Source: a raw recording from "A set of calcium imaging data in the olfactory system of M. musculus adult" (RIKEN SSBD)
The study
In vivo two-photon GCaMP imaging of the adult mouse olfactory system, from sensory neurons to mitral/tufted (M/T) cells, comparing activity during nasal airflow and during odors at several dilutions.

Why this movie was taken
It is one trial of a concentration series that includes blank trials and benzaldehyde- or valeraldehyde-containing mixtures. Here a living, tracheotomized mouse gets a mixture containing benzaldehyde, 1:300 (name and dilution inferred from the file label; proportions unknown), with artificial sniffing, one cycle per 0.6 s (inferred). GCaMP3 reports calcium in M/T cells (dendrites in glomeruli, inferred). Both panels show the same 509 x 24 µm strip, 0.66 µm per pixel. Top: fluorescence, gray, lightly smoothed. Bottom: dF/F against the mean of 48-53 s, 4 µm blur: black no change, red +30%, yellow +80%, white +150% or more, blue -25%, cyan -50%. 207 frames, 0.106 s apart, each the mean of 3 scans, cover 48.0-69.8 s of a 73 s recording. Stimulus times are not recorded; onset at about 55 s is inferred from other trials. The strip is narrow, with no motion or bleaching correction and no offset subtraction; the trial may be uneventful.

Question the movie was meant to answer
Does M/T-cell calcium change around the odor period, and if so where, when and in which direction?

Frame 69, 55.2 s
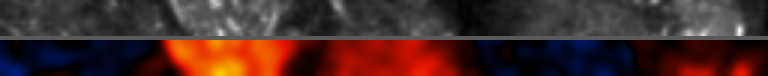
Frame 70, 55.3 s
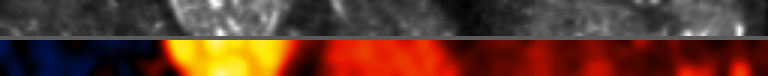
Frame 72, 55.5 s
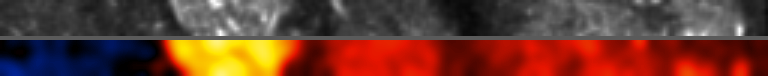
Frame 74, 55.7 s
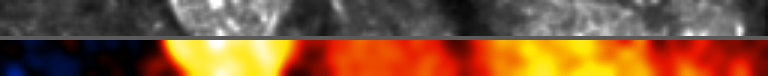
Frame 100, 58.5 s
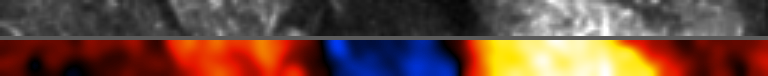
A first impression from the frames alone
One glomerulus switches from excitation to sustained suppression with nearly flattened sniff pulses, then recovers. Seen: the tuft rises to about 40% at 55.3-55.7 s, is near baseline by 56.7 s, and lies below reference at sniff peaks as well as troughs from about 58 to 62 s. The leading tuft and the tuft beyond the gap stay raised. Measured in the notes: pulses shrink from about 15% to 4-6%, and in a no-odor trial of the same field this tuft stays raised. Strip-wide dimming cannot explain a fall with opposite changes on both sides. Inference: a brief excitatory input is followed by reduced sensory-axon release (presynaptic GABA-B or dopamine, or ongoing release switched off) or by direct interneuron inhibition. The smaller pulses suggest that resting airflow input is itself gated, not that a constant inhibition is simply added.

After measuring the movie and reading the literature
Strong odor briefly excites, then silences one glomerulus
In the two strongest of four odor trials, one mouse olfactory-bulb glomerulus was excited for about two seconds and then its output-cell calcium fell well below resting level while its sniff-by-sniff rhythm nearly disappeared, as neighbouring glomeruli stayed active; why this happens was not tested.

The cause could not be tested: there is no axonal, glutamate, structural or drug measurement, and only one mouse with one trial per dilution. What follows is about one tuft.

Seen: at odor onset its calcium rises 30-40%, crosses below reference near 57.5 s and averages -15% at 59.5-61.9 s, with sniff peaks at or below -12%. Pulses fall from 14.2% to 4.4%, above a 0.3-1.2% off-frequency null, and are back to 15.1% by 65-70 s. Of five regions only this one falls; the adjacent tufts are raised with pulses 3.2 and 4.3 times baseline. Drift is about 0.4 um and the tuft's spatial pattern is kept. Frame averaging costs about 5% of a pulse, so the display and averaging did not produce this.

It occurs in three of four odor trials: marked in Bz 1:300 and Val 1:100, weak in Val 1:900, absent in Val 1:2700 and, during the odor period, in the blank. Dilution is confounded with odor identity. Recovery occurs in two of the three; Val 1:100 stays at -21%.

The first reader argued that smaller pulses mean gating of input. That is not established. Raw fluorescence falls to 0.85 and pulses to 0.31, but above a calcium-independent floor fluorescence falls to 0.27-0.34. Floors fitted separately in five trials agree (-23 to -28%), and 25 of 32 windows from four trials obey proportionality within 25%. Seven do not: at odor onset pulses are much smaller than the raised calcium predicts, and Val 1:900 pulses fall somewhat more than calcium. The right tuft shows calcium still raised with pulses nearly gone just after odor. So joint collapse describes the suppressed and recovering phases of this tuft, not a general law. The residual pulse correlates with the leading tuft (0.74), so part may be scatter.

Mechanism, by inference: lost excitatory drive (about 45%) or direct inhibition below threshold (about 38%). Persistence at 1:100 and rebound at 1:900 favour the first, as does published dual imaging in which suppressed M/T calcium nearly always came with suppressed glutamate (PMC8059884). The second is supported by the right tuft's excitation rising in the same order as the suppression, but that tuft alone fails because suppression outlives it in Val 1:100. GABA-B is less likely (PMC8578712).

Biphasic and concentration-dependent suppression of M/T tufts is in print (PMC8059884, PMC11908152). What remains is a sniff-resolved example of mean and pulse falling together in one tuft. The source paper could not be read and may plot these traces. Axonal calcium or glutamate imaging across one odor's dilution series would decide.

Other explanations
1) Direct interneuron inhibition, lateral or feedforward: about 38%. FOR: the fall in Bz300 and Val100 accompanies strong excitation of the right tuft (+95%, +71%), less in Val900 (+16%), none in Val2700 (-8%), the same order as the suppression; increasing-then-decreasing curves in sensitive glomeruli are modelled by inhibition (PMC11908152). AGAINST: in Val100 suppression persists after the right tuft has fallen to -6.6%, so that tuft alone is not enough; unseen glomeruli may be.
2) Presynaptic GABA-B or dopamine: about 10%. AGAINST: M/T suppression persisted under GABA-B block (PMC8578712). Dopamine not excluded.
3) Intrinsic after-hyperpolarization or prolonged post-excitation depression: about 5%. AGAINST: larger early excitation at 1:2700 (+46% vs +30%) without sustained suppression. FOR: the right tuft also goes flat after its own strong response (pulses 0.09 and 0.10 of baseline, F -8.0% and -6.6%, in Bz300 and Val100).
4) Motion, focus, bleaching, saturation, airflow failure, averaging: about 2%. Axial movement cannot be measured directly from one plane, but recovery within a sniff or two, opposite neighbours and r = 0.96 speak against it.

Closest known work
Nearest: PMC8059884 (opened), Moran et al. 2021, glutamate plus calcium imaging of M/T tufts. Same: biphasic excitation-suppression (3.5% of glomerulus-odor pairs), suppressed calcium with suppressed glutamate, inhalation coherence of glutamate falling with concentration (0.86 to 0.56). Left as new: in the passages I read, no account of mean calcium and airflow pulses falling together towards a floor, in one tuft followed across a mixture series.
PMC11908152 (opened), Subramanian et al. 2025: nearly half of M/T glomeruli have increasing-then-decreasing concentration curves, most in sensitive ones; benzaldehyde and methyl valerate included. Differs: the decrease is described as not a rapid adaptation, whereas here it develops over about 2-4 s.
PMC8578712 (opened): M/T suppression persists under GABA-B block.
PMC6597857 (opened): inhalation-linked suppression, also with clean air.
PMC12236928 (opened): late-activated glomeruli's M/T cells suppressed by early ones; here the suppressed tuft is among the earliest.
PMC3610170 (opened): little relevant in the passages read.
PMC13116878 (not opened): basal glomerular activity partly airflow-driven. Economo 2016, PMC6474342: unavailable.

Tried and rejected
Grayscale dF/F for absolute sizes: rejected, display black level inflates changes about 2.4-fold. Shrinkage proportional to raw fluorescence: rejected. Shrinkage proportional to fluorescence above a floor: fits 25 of 32 windows, fails 7, mainly at odor onset. Floor taken only from Val100 would be circular for Val100, so that trial was left out of the count and floors were refitted within each trial. Right tuft as sole source of inhibition: rejected by Val100. Strip-wide dimming and lateral motion: rejected. 'Not that a constant inhibition is simply added': not established, because rectified inhibition also reaches a floor. 'Stays raised in the blank': true to about 61.5 s while declining; then -7 to -8%. My earlier draft gave drift as 0.13 um and neighbour pulses as two- to fourfold larger; correct values are 0.4 um and 3.2- to 4.3-fold.

